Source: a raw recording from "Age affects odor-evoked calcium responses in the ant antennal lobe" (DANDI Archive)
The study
The authors image calcium in the antennal lobe of living clonal raider ants (Ooceraea biroi) given five general odorants, two alarm pheromones (3% or 48%) or paraffin oil solvent, and ask whether odour coding differs between ants about two weeks old (nurse-like) and two months old (forager-like).

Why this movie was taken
It is one of many recordings in that collection, here a 61-day-old worker given paraffin oil alone as the solvent control, on a day when odours were used at 3%. GCaMP6s (brighter when calcium rises) is in Orco-positive olfactory sensory neurons, whose axons end in the glomeruli. Right lobe; up is lateral, right is anterior, though the picture may be rotated or mirrored. Two-photon volumes 1.21 s apart, 40 frames, 0 to 47.18 s; stimulus triggered from 2.4 to 7.4 s. Top row: mean of 4 planes 25-70 µm deep; bottom row: mean of 4 planes 85-130 µm deep; glomeruli outside these are missed. Left: fluorescence. Right: dF/F against the first 3 volumes (dark grey none, brighter a rise, black a fall). Pixels 0.385 µm. Aligned in x and y only; depth shifts can cause flicker or mottling, and bleaching, which is uncorrected, can cause slow dimming.

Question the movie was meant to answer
Does fluorescence in the glomeruli change when the solvent alone is delivered, and if so when and where?

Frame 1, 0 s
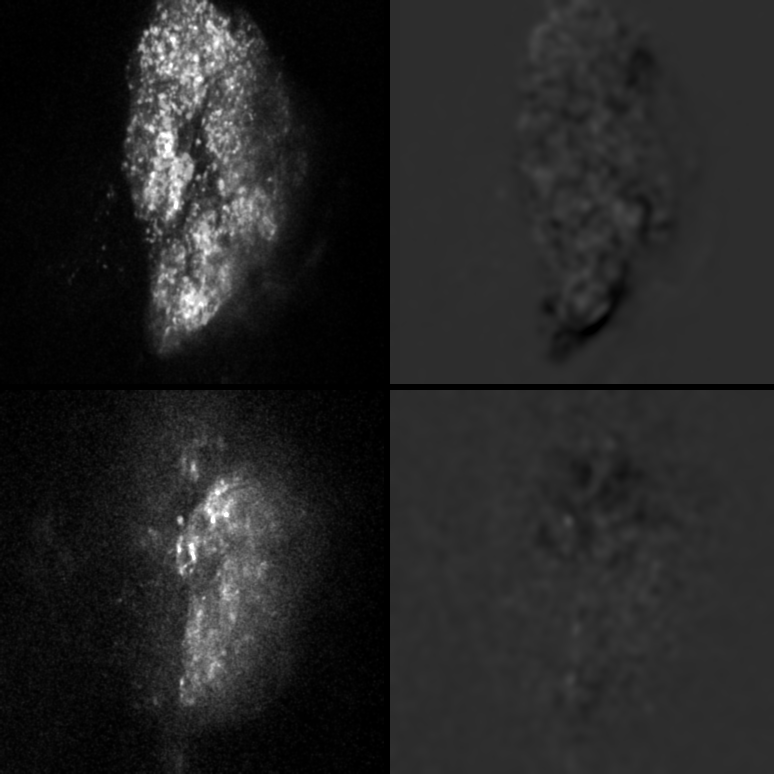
The olfactory sensory neurons of this ant send their axons from the antenna into the right antennal lobe, where they end in glomeruli. In insects generally, axons carrying the same receptor converge on the same glomerulus. Each receptor pairs with Orco to form an odour-gated cation channel, so a suitable odour depolarises the neuron, drives spikes to its terminals and opens calcium channels there. GCaMP6s would report that calcium as brightening confined to particular glomeruli, outlasting the influx somewhat because the sensor decays slowly. Paraffin oil alone tests whether the solvent, or the delivery itself, recruits any of these axons.

With 2.4 s to go before the trigger, the axons are unstimulated. Their basal GCaMP6s fluorescence outlines densely packed, granular neuropil split by a darker cleft in the shallow planes. The deep terminals are several times dimmer, which their separately stretched contrast hides, probably because tissue scatters the light; a few bright patches stand out toward the lateral side. No glomerulus stands out in dF/F, which shows only fine mottling. The dark crescent hugging the medial edge of the shallow neuropil is more likely a slight tissue shift than low calcium, since it follows a sharp boundary rather than filling a glomerulus.

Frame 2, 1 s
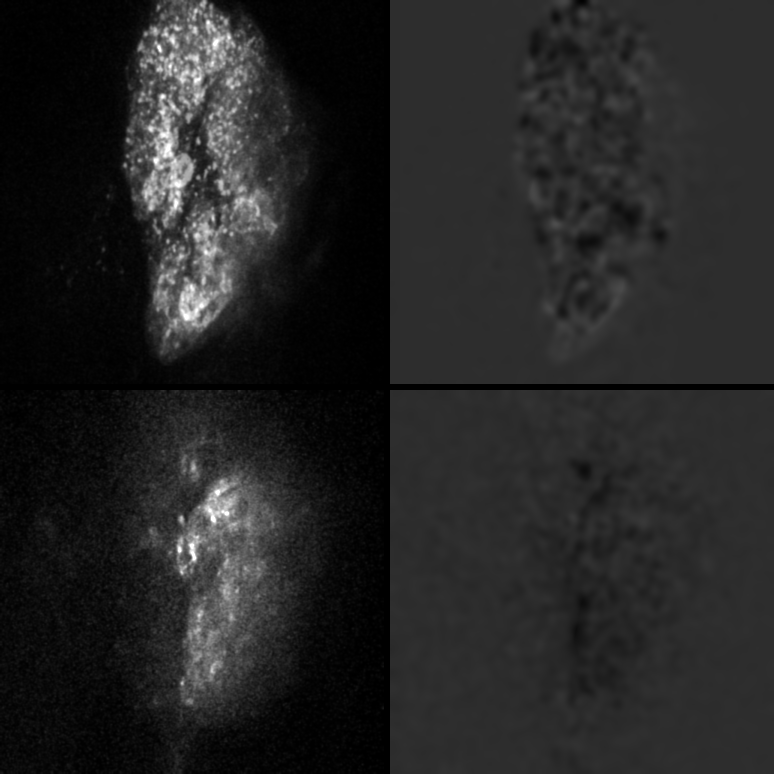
The olfactory sensory axons are still unstimulated, with the trigger about 1.2 s away, and the shallow antennal lobe has moved clearly on its own. The dark crescent along the medial edge of the shallow neuropil has given way to a brighter rim, while neighbouring patches that were neutral have darkened, and the fine texture of the lobe matches the first volume rather poorly. A calcium signal should fill a glomerulus, whereas these paired light and dark changes follow borders, which supports the earlier reading of a shift, probably in depth. Because this displaced volume is one of the three that define the baseline, later dF/F will partly report departure from it.

The new level cuts some glomeruli differently. Near the medial tip and beside the cleft, rounded units now show brighter rims around dimmer centres. In honeybees, one class of sensory axons ends mainly in the outer region of a glomerulus (PMC4148592), and a similar arrangement could explain these rings here. The deep terminals dim slightly throughout, by about 4%, and more along their posterior border and in the most lateral cluster. No glomerulus has responded, and changes of this size set a floor for judging any solvent response.

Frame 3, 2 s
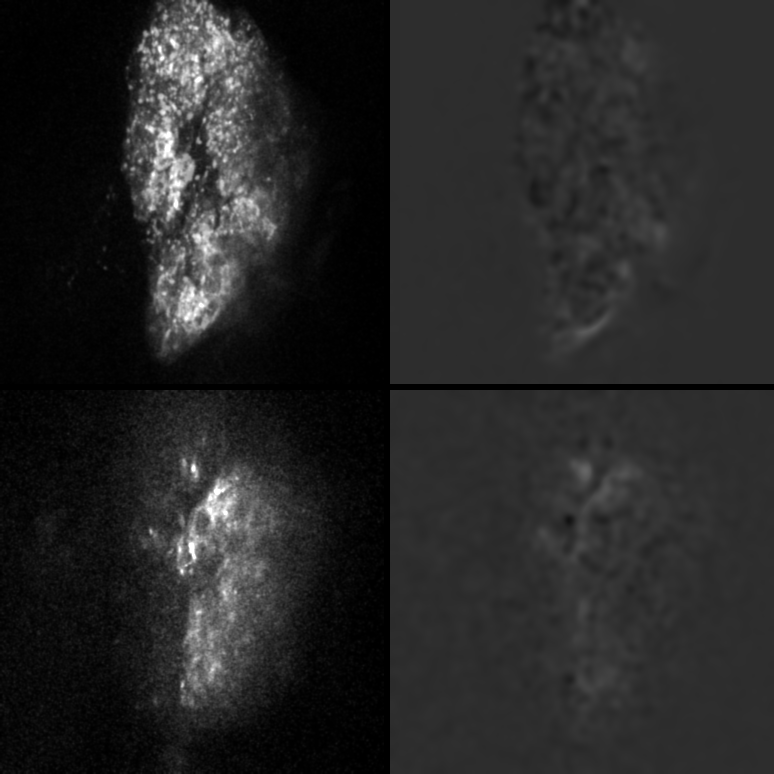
The olfactory sensory axons show no clear glomerular response as the trigger arrives, at about the start of this volume. Vapour probably still has to travel to the antenna before any receptor could bind it.

The deep terminals brighten slightly overall and along their posterior border, much where they were dark a volume ago; the most lateral cluster rises more, by about 20 to 30%. A thin curved strand now joins the lateral clusters, with a dark spot beside it, as if a glomerular edge or axon bundle had moved into the imaged depth. In the shallow neuropil, a bright arc likewise follows the medial-anterior margin while the interior stays mottled. Calcium entering terminals should fill a glomerulus rather than trace its boundary, so continuing tissue movement explains this better than firing, although spontaneous firing in the lateral cluster cannot be excluded.

This volume completes the baseline, and deviations across those three volumes must roughly cancel, which partly accounts for the reversal of sign. A very early response would also be partly subtracted here, but sustained activity should stand out in later volumes.

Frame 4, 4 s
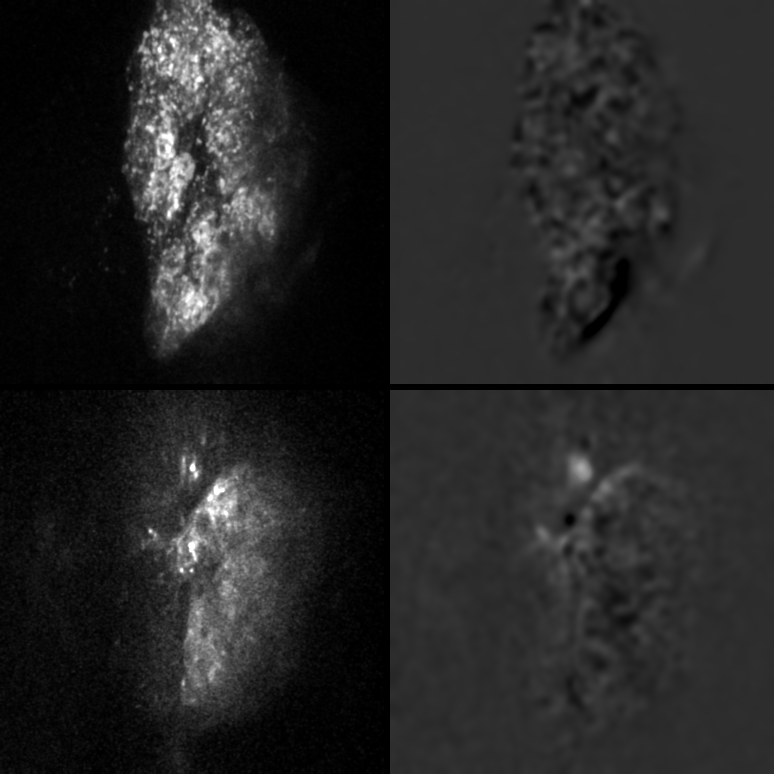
About 1.2 s after the trigger, the antennal lobe has moved again, much as it did before the trigger, and no glomerulus clearly reports a solvent response. The shallow neuropil has lost signal in a sharp crescent along its medial-anterior margin, where it was bright a volume ago, while light and dark mottling has strengthened throughout. The same margin was dark at 0 s, and the lobe's fine texture now resembles the 0 s volume much more than the 1 s volume, so the border has probably swung back rather than lost calcium. The ant may be moving muscles or shifting haemolymph, but the motion began before the trigger, so it need not be a reaction to the delivery.

Among the deep terminals, the most lateral small cluster is now a compact spot about 8 µm across, brighter by up to about 70%, the best candidate for calcium entry so far. However, it was already brightening at 2 s, and it appears with a dark neighbour and a bright strip along the adjoining neuropil border, so displacement remains likelier. Brightening that persists once the tissue settles would favour axonal firing.

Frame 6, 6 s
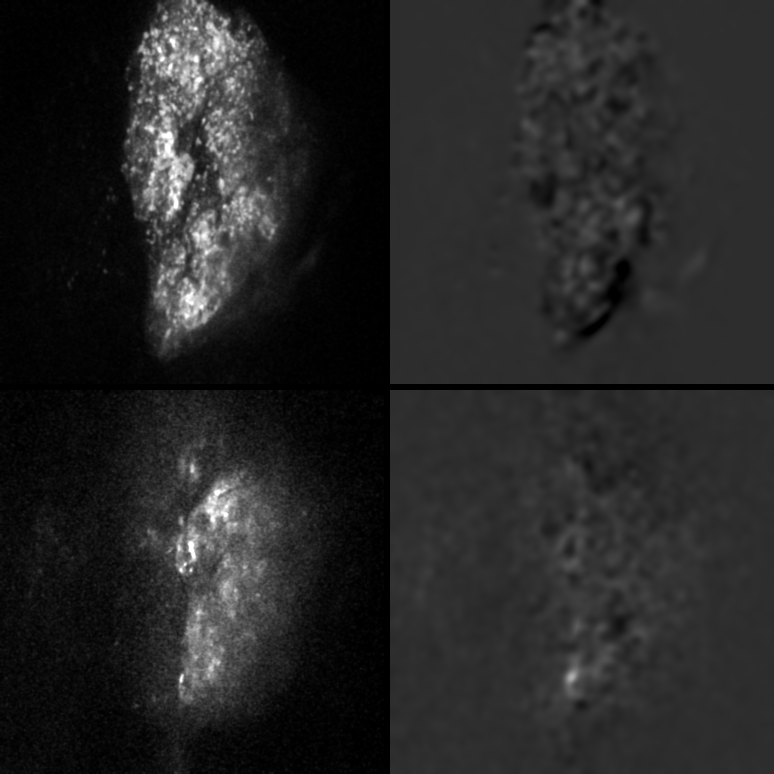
Solvent delivery is still under way, 3.6 s after the trigger, and the sensory axons produce their strongest candidate signal. At the medial end of the deep posterior border a focus has brightened, faintly one volume ago and by up to about 70% now. Its onset during delivery would suit axonal firing, but it is only about 5 µm across and lies on a bright strand at the edge, where a bundle or terminal could have moved into the imaged depth. Slow decay in place would strengthen the calcium reading; a sudden loss or reversal would favour movement without proving it.

The most lateral deep cluster, the earlier candidate, weakened and is now near baseline. Calcium clearance with GCaMP6s decay could take about this long, but the dark spot beside it and the bright border strip faded over the same interval, which favours displacement. The shallow neuropil's dark medial-anterior crescent deepened a little, then thinned, and the mottling softened, as if that level had partly moved back.

A rounded patch on the shallow posterior border has meanwhile begun to dim, by about 12%. Its onset during delivery makes suppressed firing possible, though a small depth shift could do the same.

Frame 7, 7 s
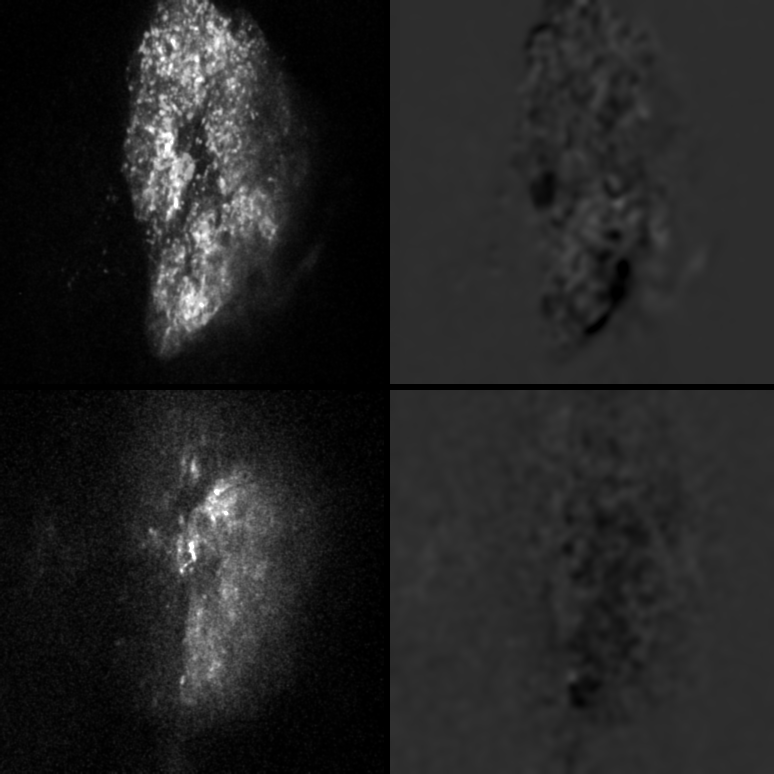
The deep focus flagged at 6 s collapsed within one volume, from about 70% above baseline to roughly 10%, while the tissue just beside it went dark. GCaMP6s signals elsewhere can halve in 0.4 to 1.8 s (PMC4177405), so the fall alone could follow a brief burst. But the adjoining border dropped below baseline and most of the deep neuropil dimmed in the same volume, across many glomeruli at once, so a bright axon bundle or terminal probably moved into the imaged depth and out again.

Odours can silence some insect sensory neurons, but a simultaneous step of about 10 percentage points, spanning unit boundaries, fits a depth shift better; bleaching would be gradual. In the shallow neuropil, the medial-anterior crescent persists and the rounded patch on the posterior border has darkened further, to nearly 20% below baseline.

With delivery almost over, no glomerulus has shown a sustained rise, though movement could hide a weak one. A late onset is still possible: in a recording of another ant given 48% alarm pheromone, a deep glomerulus first brightened in this same volume and stayed bright for many seconds.

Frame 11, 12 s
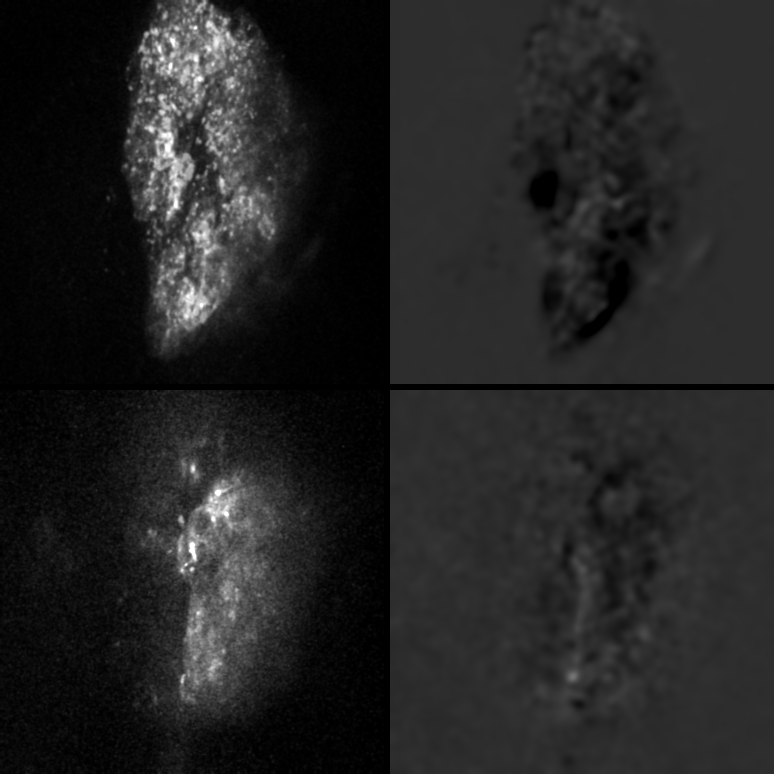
Delivery ended about 4.7 s ago, and no glomerulus shows a sustained calcium rise, either during the pulse or as an off-response. Among the deep terminals, small lateral foci brightened at 8 s and faded by 10 s, while the broad dimming eased at 10 s, partly returned at 11 s and eased again by 12 s. The focus at the medial end of the posterior border, largely lost at 7 s, returned at its old position at 11 to 12 s, reaching about 40%, now with a thin bright line along that border. Its return after the pulse suggests that movement carries a bright axon bundle in and out of the imaged depth, though repeated firing there is not excluded.

The rounded dark patch on the posterior border of the shallow neuropil is different: it darkened to about 30% below baseline and enlarged over successive volumes to roughly 13 µm across, the size of a glomerulus. Because it began during delivery, suppressed basal firing could explain it, but the medial-anterior crescent persists and has widened again, so sustained displacement remains likelier. Recovery in this patch alone would favour suppression.

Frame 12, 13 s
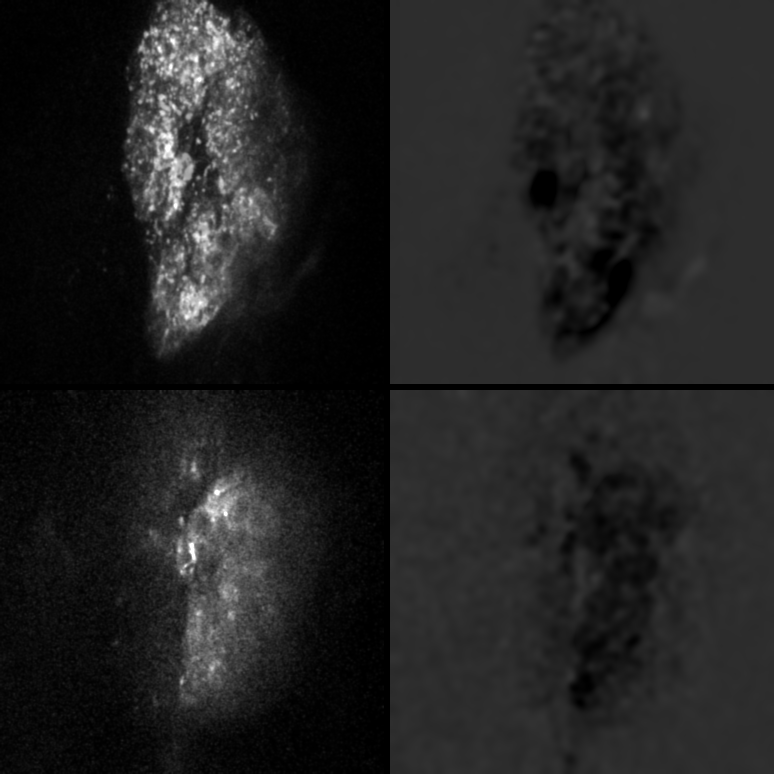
The deep sensory terminals dim together in one volume, about 6 s after delivery ended, and again no glomerulus shows a calcium rise. The focus at the medial end of the posterior border has gone from the brightest deep spot to about baseline, the thin line above it has largely faded, and dimming now spans nearly all of the deep neuropil and its small lateral clusters. The dimming has much the same spatial pattern as the 7 s event, but with no delivery under way. Synchronous silencing of axons from many receptor types is possible, but a repeated pattern shared across glomeruli fits recurrent depth movement better, perhaps driven by the ant's own muscles or haemolymph pumping.

The shallow patch on the posterior border stays dark and has not recovered, while loss beside the medial-anterior crescent has spread slightly inward. Both still look like sustained displacement, though suppressed basal firing in the posterior patch cannot be excluded.

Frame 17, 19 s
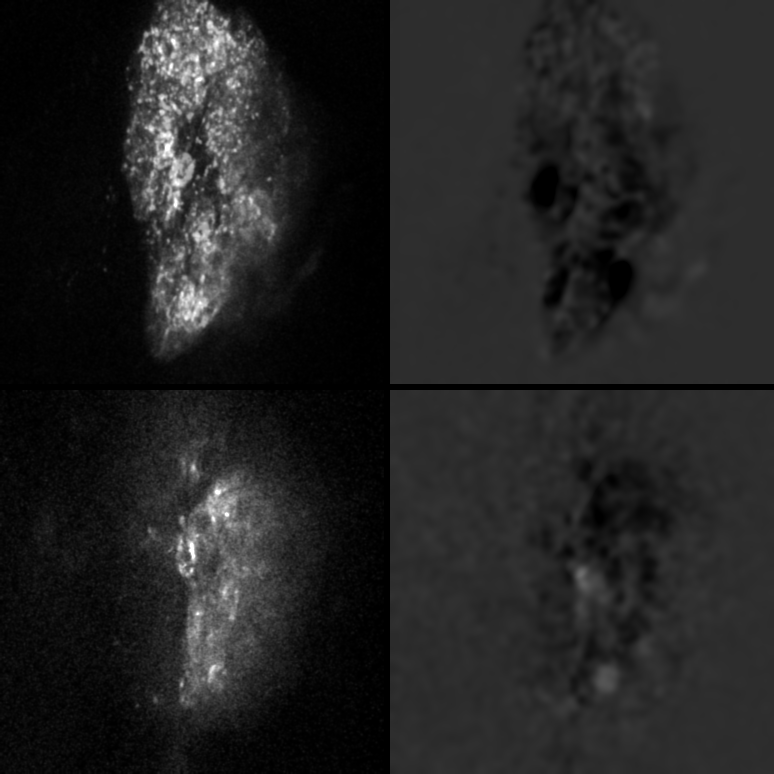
Two compact foci now brighten among the deep sensory terminals and, being rounded and lasting, look more like glomerular calcium signals than the earlier flickers, although delivery ended nearly 12 s ago. The one near the medial end, about 9 µm across and some 20% above baseline, sits just anterior to the earlier flickering focus. It appeared faintly at 16 s, vanished at 17 s, then returned and strengthened through 19 s. The other, midway along the posterior border, began as a small spot at 17 s, grew by 18 s and has held since at about 30%. Spontaneous firing could produce either, but bright strands and a curved profile became clearer in the same deep tissue as its medial-posterior dimming lifted, so changing depth remains likelier. A direct solvent response would be oddly late.

In the shallow neuropil, the medial-anterior crescent has contracted into a compact patch, and another patch has darkened on the opposite, posterior border. The original posterior patch also persists. Such redistributed loss favours continuing deformation over selective silencing.

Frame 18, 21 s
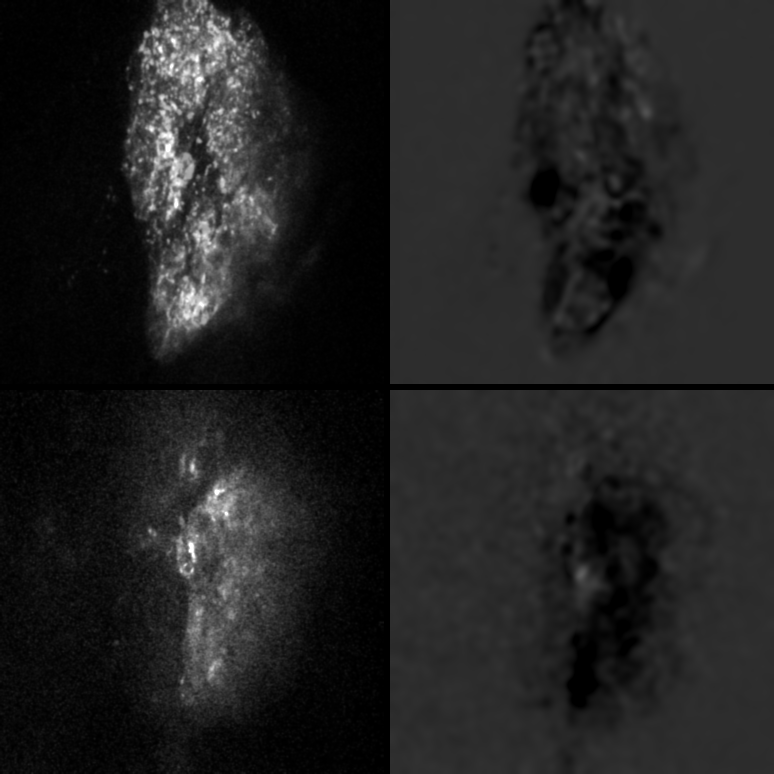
The deep sensory terminals have dimmed together again, more than 13 s after delivery ended, and the rounded medial focus, one of the two candidates for calcium entry at 19 s, did not survive it. That focus fell from clearly bright to below baseline within one volume, while the neighbouring medial-posterior border went strongly dark. A spent burst should return the focus to rest, not carry it and its surroundings below it, so a bright terminal or bundle probably left the imaged depth. The small lateral clusters look crisper as the main neuropil fades, which suits a depth change better than silencing of all the axons. With 7 s and 13 s, this is another broad dimming, and it has no fixed relation to the pulse.

The focus midway along the posterior border persists, slightly smaller. Spontaneous firing remains possible, but it sits beside a bright ring-shaped profile whose small displacement could also produce it.

In the shallow neuropil, dark loss traces the medial-anterior margin again, reversing its contraction at 19 s, while the original posterior patch persists.

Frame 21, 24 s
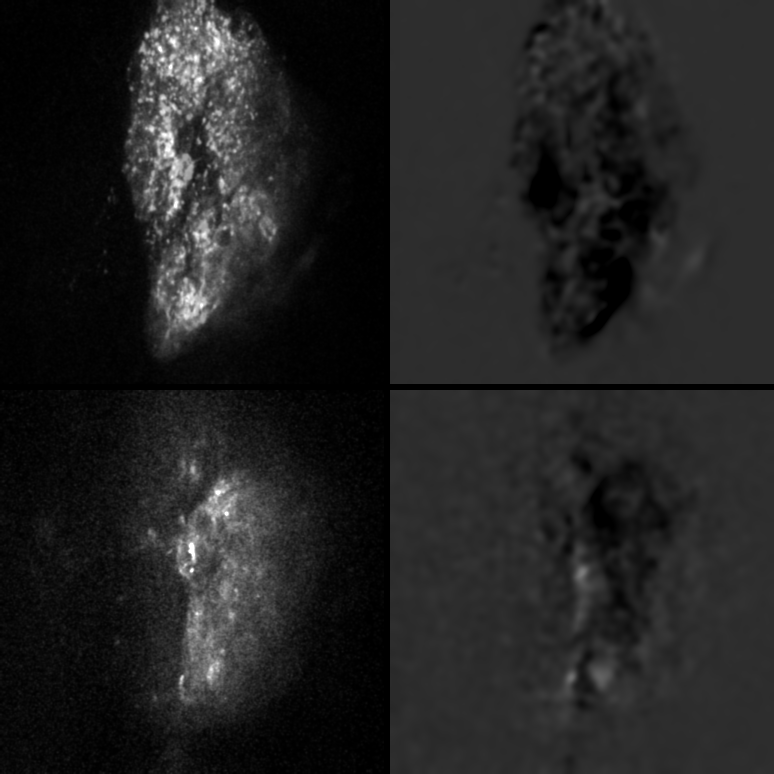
The deep sensory terminals recover together nearly 17 s after delivery ended, and the medial focus lost at 21 s comes back with them, which supports tissue moving through the imaged depth rather than fresh firing. The broad dimming held at 22 s, began lifting at 23 s as the rounded focus faintly reappeared, and by 24 s had cleared medially. There the posterior-border focus also returned, reversing from strongly dark to bright in one volume. Recurrent spontaneous firing could light the rounded focus, but would not explain the neighbouring reversal or the wider recovery. The focus midway along that border has persisted, but it now extends into a thin strip along the edge, more like a displaced boundary than a filling glomerulus.

As the deep terminals brighten, loss widens in the shallow neuropil, both along the medial-anterior margin and in the posterior patch. These opposite changes fit the lobe shifting or tilting in depth, with no sign of a delayed solvent response.

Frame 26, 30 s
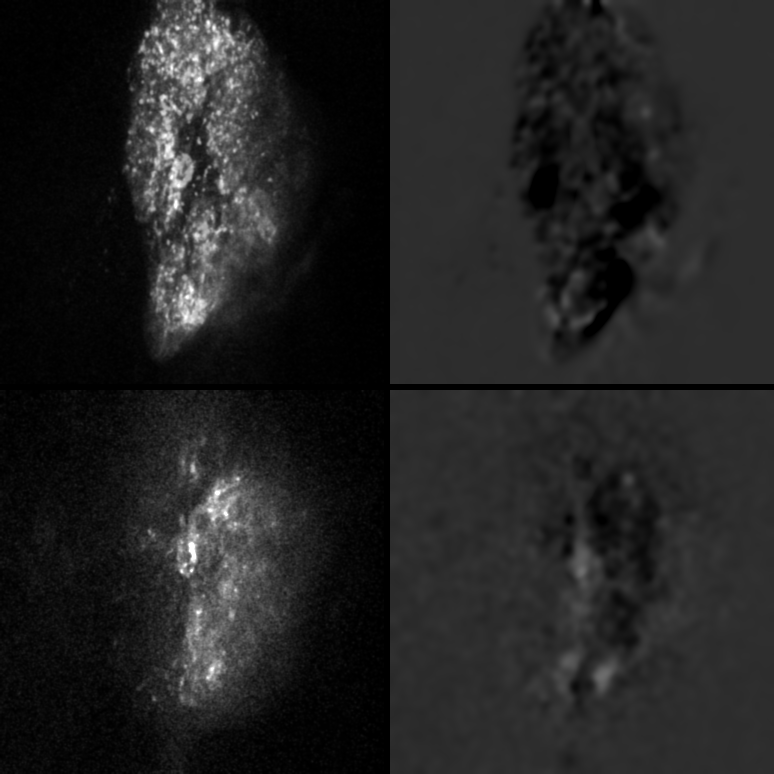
The antennal lobe stays displaced and keeps shifting by smaller amounts, and nearly 23 s after delivery ended its sensory axons still show no solvent response. Deep terminals near the medial end keep two bright foci flanking a dark strip. Both strengthened to 28 s, dipped together at 29 s and partly returned by 30 s. Two glomeruli firing together could brighten as a pair, and GCaMP6s might just follow such a dip, but the dark strip between them and matching changes in the tissue around them suggest a shifted profile. The focus midway along the posterior border faded, spread and then re-formed as an elongated strip, again more like a moving boundary than a filling glomerulus.

In the shallow neuropil, the posterior and medial-anterior losses persist, and another on the anterior border has consolidated into a compact patch since 24 s. At 30 s bright arcs also appear within the medial tip. Reduced basal firing in a few glomeruli remains possible, but bright rims and arcs beside the losses favour displacement. Bleaching may add to the overall dimming, though not to such sharp patches.

